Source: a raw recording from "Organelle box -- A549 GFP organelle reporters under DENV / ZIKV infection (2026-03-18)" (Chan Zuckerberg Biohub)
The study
Live A549 human lung adenocarcinoma cells, each well carrying one GFP-tagged organelle marker (six markers in all), were imaged in 3D every 6 h on a spinning-disk confocal in two uninfected wells, a Dengue-virus well and a Zika-virus well. The collection allows organelle and cell appearance to be compared across these conditions over time.

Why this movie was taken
It is one of 9 fields from the Dengue well (C5) with this marker; comparison fields are Zika (D5) and uninfected (A5, B5). It was not chosen for what it shows. Left: GFP-tagged ATP1B3, a plasma membrane marker, as a maximum projection that may not span the cells' whole depth, shown reduced in size with gamma 0.7 and fixed contrast; the brightest parts can saturate. Right: label-free phase of the same field, one plane. Scale 0.353 µm per pixel. Four frames, at 0, 6, 12 and 18 h after the first; filming began a few hours after virus was added, dose not given. No channel reports which cells are infected. Cells can move, divide or detach unseen between frames. Bleaching, drift and focus are uncorrected. Fields of one well may overlap and are not independent replicates.

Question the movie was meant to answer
In a well given Dengue virus, do ATP1B3 signal and distribution, and cell shape, number and arrangement, change over 18 h, and if so how?

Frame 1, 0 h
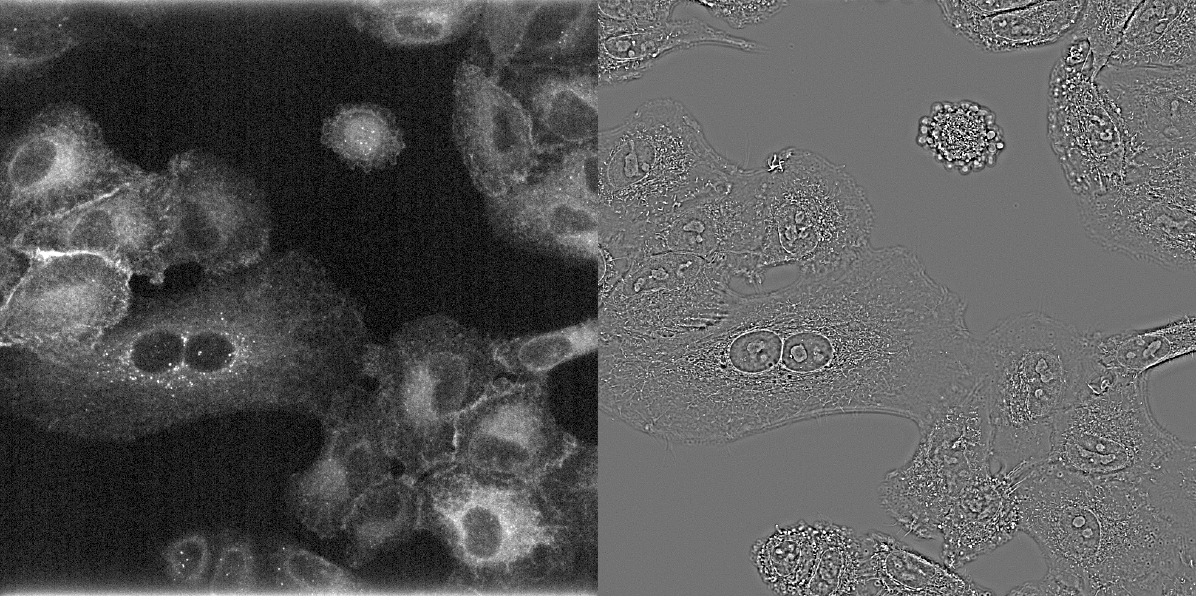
The A549 cells are adherent lung epithelial cells, and at the start they sit in loose islands with open substrate between them. ATP1B3 is the β3 subunit of the Na⁺/K⁺-ATPase. From other work, β subunits fold with the catalytic α subunit in the ER and escort it to the surface, where the pump maintains the ion gradients that set cell volume and membrane potential; surface pumps are also internalised into endosomes.

Both ends of that route seem to be present here. ATP1B3 is brightest along some cell–cell contacts, where two upright membranes add together, while the haze around the dark nuclei is probably ER and Golgi pools plus membrane above and below. Brightness differs widely between neighbours, so expression or cell thickness varies. One very large, thinly spread cell holds two closely apposed nuclei, probably after failed cytokinesis, ringed by ATP1B3 puncta that could be endosomes or lysosomes. An isolated cell is round and covered in blebs, so it may be dying or poorly attached.

Dengue replicates on remodelled ER, so infection could disturb ATP1B3 delivery, adhesion or survival. Most cells are still flat and spread, and nothing here identifies infected ones; the binucleate and blebbing cells cannot be credited to virus.

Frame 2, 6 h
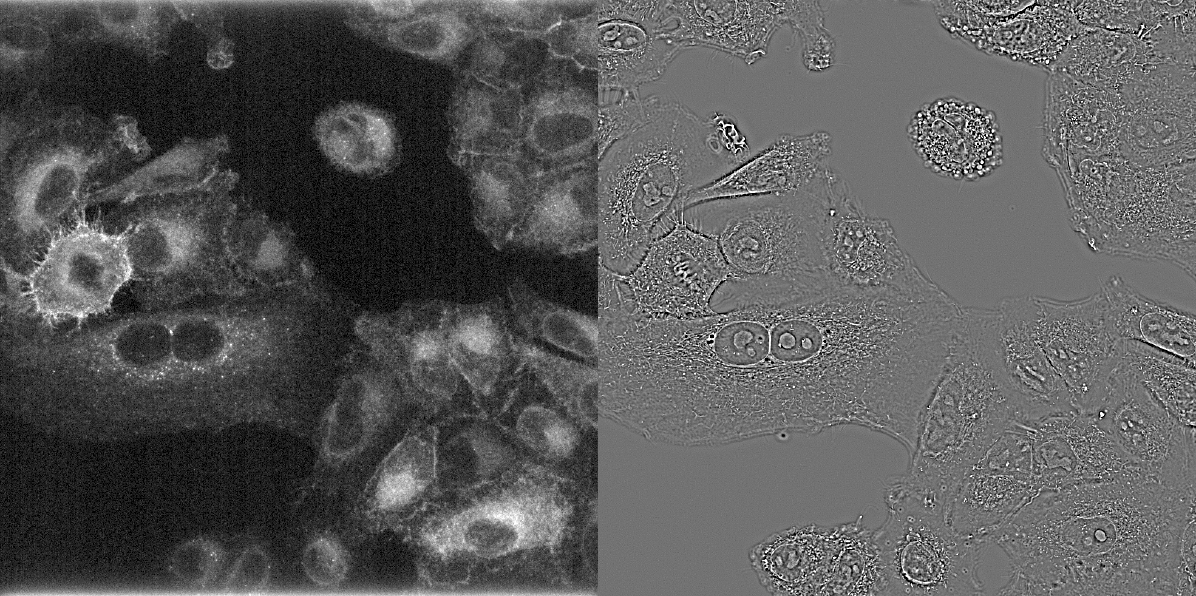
The islands are remodelling while their cells stay alive and divide. In the left island, the cell behind the brightest contact has entered mitosis: its nuclear outline and nucleoli are gone, and phase shows short, coarse bars stacked into a band, as expected for condensed chromosomes near metaphase. ATP1B3-bearing ER and membranes are kept out of that central zone. The cell has pulled inward, leaving spiky membrane tethers to its neighbours and substrate, and its ATP1B3 is bright over body and spikes, as expected when the same membrane folds into a smaller, taller cell; new delivery is not required.

In the lower-right island, cells have spread into open substrate and formed new, straight ATP1B3-lined contacts. Two small neighbours sit where one larger cell lay, probably daughters, each with a compact juxtanuclear pool, likely Golgi; several other cells now have such a pool too.

The isolated round cell is larger and still blebbed, but phase now resolves two apposed nuclei with smooth outlines, so dying looks less likely; a finished or failed division would fit. The giant binucleate cell persists with its puncta. None of this is specific to Dengue.

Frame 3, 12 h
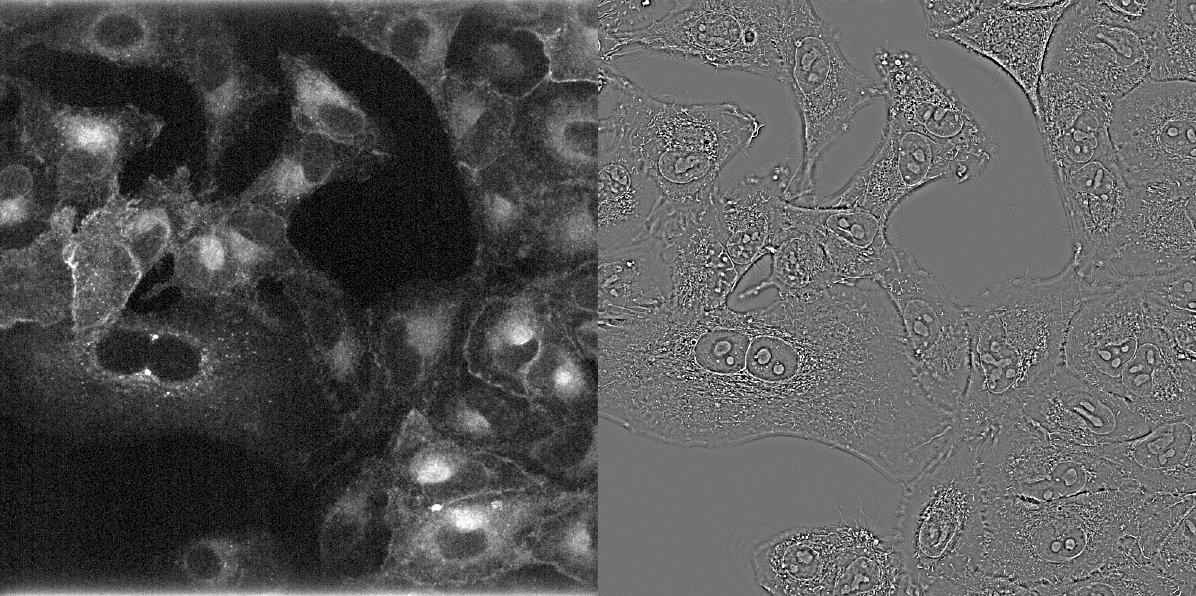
The islands are joining up as cells spread, with no sign of widespread loss. The mitotic cell has respread into a flat, polygonal cell with ATP1B3-lined contacts, but its division may have gone wrong. Phase shows its nuclear material pushed to one side as an irregular, folded outline with several small bright bodies, probably nucleoli, rather than one smooth oval. Chromosomes that fail to segregate can re-form a lobed or fragmented nucleus like this. The smaller cell beside it has its own smoother nucleus and could be a sister or the neighbour already present; six hours went unseen. The isolated round cell has been replaced by two attached, elongated cells that reach the left island, which supports division or delayed spreading over death.

Bright, compact ATP1B3 pools beside many nuclei, already appearing at 6 h, now stand out more because the rest of the cell signal has weakened a little. These are probably Golgi or recycling compartments. Slower export, altered Golgi or a change in focus could each raise their share; virus is one possible cause, not shown here.

The giant cell keeps both nuclei undivided, and its brightest puncta now gather at the two clefts between them, perhaps as endosomes or lysosomes.

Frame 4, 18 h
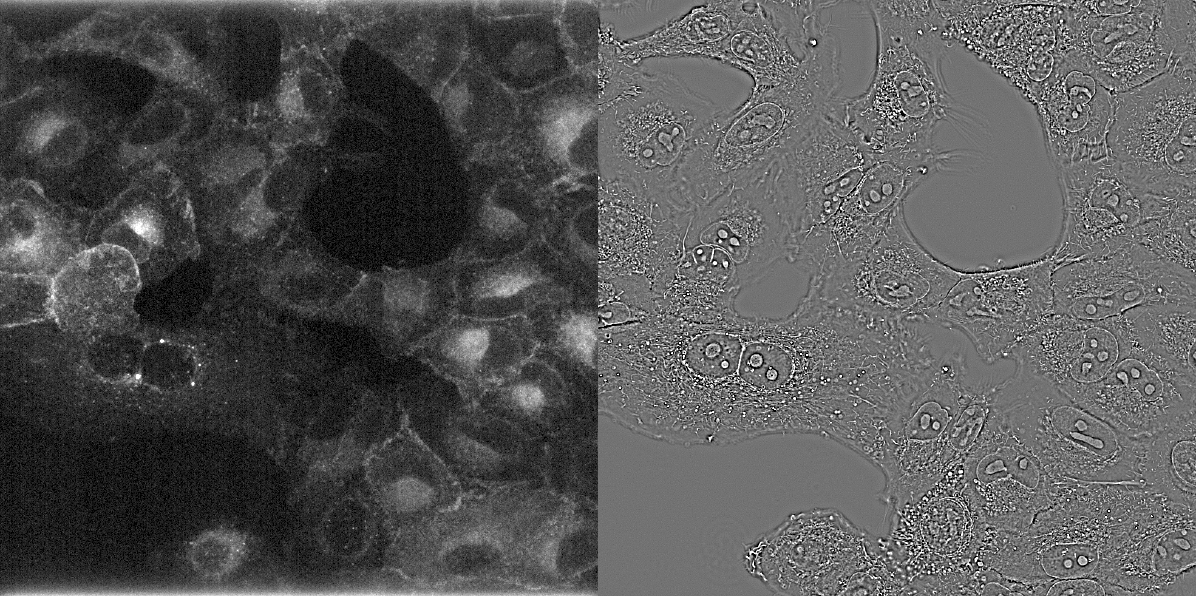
The cells are still motile, now rearranging a nearly joined sheet while their ATP1B3 weakens. Cells crawl into the bare strips and narrow the large central gap, and one cell pulls back from its edge, leaving thin retraction fibres. Beside the giant cell one gap persists and another has opened, so this is not one-way closure. No cell has rounded up, but a cell at the edge of the lower-right island is crowded with refractile vesicles or blebs and may be stressed.

The cell that was in mitosis now has a smooth, rounded free edge covered in ATP1B3. Phase shows its nucleus just inside that edge, split into lobes by bright lines and holding several nucleoli. This supports a faulty mitosis, with the cell surviving in interphase.

ATP1B3 has dimmed over contacts, cell bodies and juxtanuclear pools together. The brightest cell of the lower-right island, recognisable by its two round nucleoli, has lost over a third of its perinuclear signal since 12 h and its bright pool. So dimmer pools do not show that export has recovered; less synthesis, more turnover or focus could act on the whole cell.

In the giant cell the nuclei remain paired, and bright puncta now also lie along one nucleus's outer rim, so the cleft clustering was not fixed. Refractile granules, perhaps lipid droplets or vacuoles, have become conspicuous in its cytoplasm. No frame identifies infected cells, so none of this can be assigned to Dengue from this field alone.

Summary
ATP1B3 carries the Na⁺/K⁺-ATPase from ER to surface (known from other work), so its signal combines secretory and endosomal pools with plasma membrane. At 0 h, loose A549 islands have some bright contacts, a giant binucleate cell ringed by puncta, and an isolated blebbing cell. By 6 h, one cell is in mitosis, contracted on spiky tethers with its chromosomes in a band; the isolated cell shows two nuclei, and neighbours spread. By 12 h, the mitotic cell has respread with an irregular, folded nucleus, and two attached cells occupy the place of the isolated one. Compact juxtanuclear pools, probably Golgi or recycling compartments, appear by 6 h and stand out most at 12 h. By 18 h, the sheet is nearly joined but still opening and closing gaps, the formerly mitotic cell has a clearly lobed nucleus, and ATP1B3 is dimmer over contacts, bodies and pools.

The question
Partly. Cells spread from separate islands into a nearly continuous sheet, covering about two thirds of the field at 0 h and 84% at 18 h, through division, spreading and perhaps arrival from outside. Most become flat and polygonal, with no widespread rounding or loss. Uninfected fields fill in too, and at least one also holds blebbing cells early on, so these features are not a Dengue effect.

ATP1B3 differs from the controls. Mean signal over cells falls about 28% in 18 h here, and by about a third in a second Dengue field and a Zika field; in three uninfected fields from two wells it holds or rises (0 to +17%). Fine contact and edge signal falls 20–34% in the virus fields and changes by less than 10% in the uninfected ones. The juxtanuclear share of the signal rises in the virus fields (here about 1.5-fold by 12 h and 1.3-fold at 18 h) and is flat or falls in the uninfected ones. Equal bleaching in every well would not explain this. Infection is a plausible cause: in other work Dengue represses host translation, including in A549 cells (PMC5225315). But only one Dengue well and one Zika field were compared, infected cells are not identified, and well-to-well, focus or depth differences remain possible. This is an association, not proof.

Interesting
1. ATP1B3 drops overall while its compact juxtanuclear pool takes a larger share, in both virus wells and not in the uninfected fields. Reduced synthesis with slower exit from the Golgi would fit; Dengue and Zika expand the Golgi in other cell types (PMC8648732), though there it became more dispersed, not more compact. Moderate confidence in the pattern, low in cause; test with a Golgi marker, timed cargo release, viral antigen staining and more wells.

2. One cell seen in mitosis at 6 h has a folded nucleus at 12 h and a lobed one with several nucleoli at 18 h, so chromosome segregation or cytokinesis probably failed. Zika raises mitotic errors in neural progenitors (PMC5180086), but cancer cells make such errors unaided, and this is one cell; count lobed nuclei across wells with DNA staining and faster imaging.

3. The giant cell keeps two apposed nuclei for 18 h without dividing. Its ATP1B3 puncta go from many and scattered (0 h) to fewer, with the brightest at the nuclear clefts and rim (12–18 h), and refractile granules become conspicuous in its cytoplasm at 18 h. Endosomes or lysosomes may be clustering and droplets or vacuoles forming. The change is fairly clear, its meaning uncertain; test with LAMP1, Rab and lipid-droplet markers.

4. Nucleoli look more compact and rounded later than at 0 h, in the giant cell from about 6 h. Altered ribosome production is possible, and Dengue capsid protein enters nucleoli and disturbs them in other work (PMC5709411), but focus or flattening could explain it. Low confidence; test with fibrillarin staining, nascent rRNA labelling and viral antigen.

